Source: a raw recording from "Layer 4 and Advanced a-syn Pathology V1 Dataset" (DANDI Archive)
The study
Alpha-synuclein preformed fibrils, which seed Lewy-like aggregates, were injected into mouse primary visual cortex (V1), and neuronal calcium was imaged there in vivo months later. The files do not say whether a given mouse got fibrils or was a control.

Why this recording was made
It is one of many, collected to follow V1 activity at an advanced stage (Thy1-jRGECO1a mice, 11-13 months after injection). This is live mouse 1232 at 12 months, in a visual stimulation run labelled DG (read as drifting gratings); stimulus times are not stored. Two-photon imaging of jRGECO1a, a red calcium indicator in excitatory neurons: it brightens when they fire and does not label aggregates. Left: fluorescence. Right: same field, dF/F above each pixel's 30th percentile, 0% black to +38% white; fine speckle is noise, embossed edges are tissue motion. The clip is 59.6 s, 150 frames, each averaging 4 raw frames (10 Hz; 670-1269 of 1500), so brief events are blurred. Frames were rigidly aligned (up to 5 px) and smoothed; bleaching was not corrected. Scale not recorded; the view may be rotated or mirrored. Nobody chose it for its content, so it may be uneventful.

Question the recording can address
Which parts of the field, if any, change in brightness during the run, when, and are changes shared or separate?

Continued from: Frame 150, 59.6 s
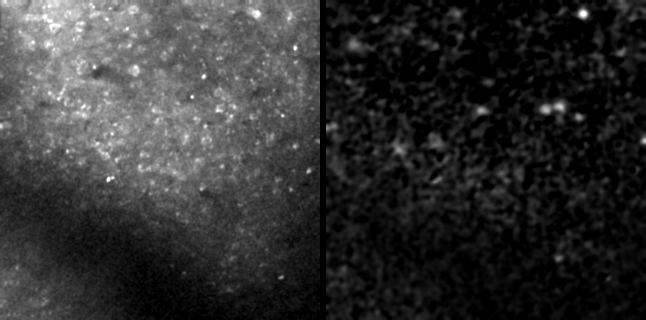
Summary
Excitatory V1 neurons fire, calcium enters and jRGECO1a brightens, then clearance dims it. In this patch somatic activity stayed sparse and kept changing hands, but in a paced order. Compact somata or processes were active at 0.0 s. A staggered group rose at 4.0-5.2 s with broad neuropil peaking near 5.6 s, and another wave followed at 8.0-10.0 s. Upper cells then fired strongly at 10.4-11.2 s while neuropil fell.

Neuropil rose and sank across the whole field, with deep troughs at 22.4, 34.4, 38.8 and 42.4 s. The tissue under the vessel shadow followed, but bright puncta and cell outlines kept their contrast (about 1% change against an 8% neuropil fall), so these were probably lulls in shared axonal and dendritic activity, not losses of light or detection. Some cells signalled into or out of troughs, including a ring-shaped soma at 23.2-23.6 s and a border pair at 37.6 s. The same small groups returned: one pair at 9.6, 21.6, 41.6 and 53.6 s, another site with a central patch at 13.6, 25.6, 45.6 and 57.6 s. Depth shifts clouded readings at 1.6 and 45.2 s, and slight motion at 56.8 s.

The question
The movie answers this well. Many compact cells brighten and fade separately, and close neighbours often differ (6.4, 23.6, 59.6 s). Other changes are shared: groups of cells light together (57.2-57.6 s), and neuropil rises and falls across the field, including under the shadow (5.6, 9.6, 22.4-23.6, 34.0-36.0, 57.2 s). Both kinds follow a common 4.0 s clock. The pattern of active cells resembles itself at lags of 4, 8, 12, 20, 32 and 44 s and is least alike halfway between. A stimulus cycle is the likeliest pacemaker, since other DG runs in this dataset show the same period and a spontaneous run does not. Stimulus times are not stored, so which grating drove which cell is unknown, and treatment identity and aggregates are not available to judge pathology.

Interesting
1. Neuropil and soma signals both carry a 4.0 s rhythm, the neuropil with a 2 s harmonic. It appears in five DG runs from three mice and is absent from the one spontaneous run, from another mouse. In this clip the neuropil rhythm grows with local brightness, so uniform monitor-light leakage is at most a small part. Confidence is high for the rhythm and moderate to high for a stimulus cause. Stimulus logs would test it.

2. Active sets recur best at 12 and 32 s. This would fit eight 4 s steps repeated in order, with 12 and 20 s gaps between two steps that drive the same cells, perhaps gratings of one orientation moving in opposite directions. Several sites active near 6 s recur at 37.6 s in the same way. Confidence is high for the recurrence and low to moderate for the sequence. Grating identities and the full 1500-frame run would test it.

3. Many small puncta stay bright in fluorescence without matching dF/F signals. jRGECO1a is known to accumulate in lysosomes in V1 neurons and in Thy1-jRGECO1a lines [PMC4846379, PMC6181368]; lipofuscin is another possibility in older mice. Confidence is high that they are not activity and moderate for lysosomes. Spectral imaging and LAMP1 staining would test it.

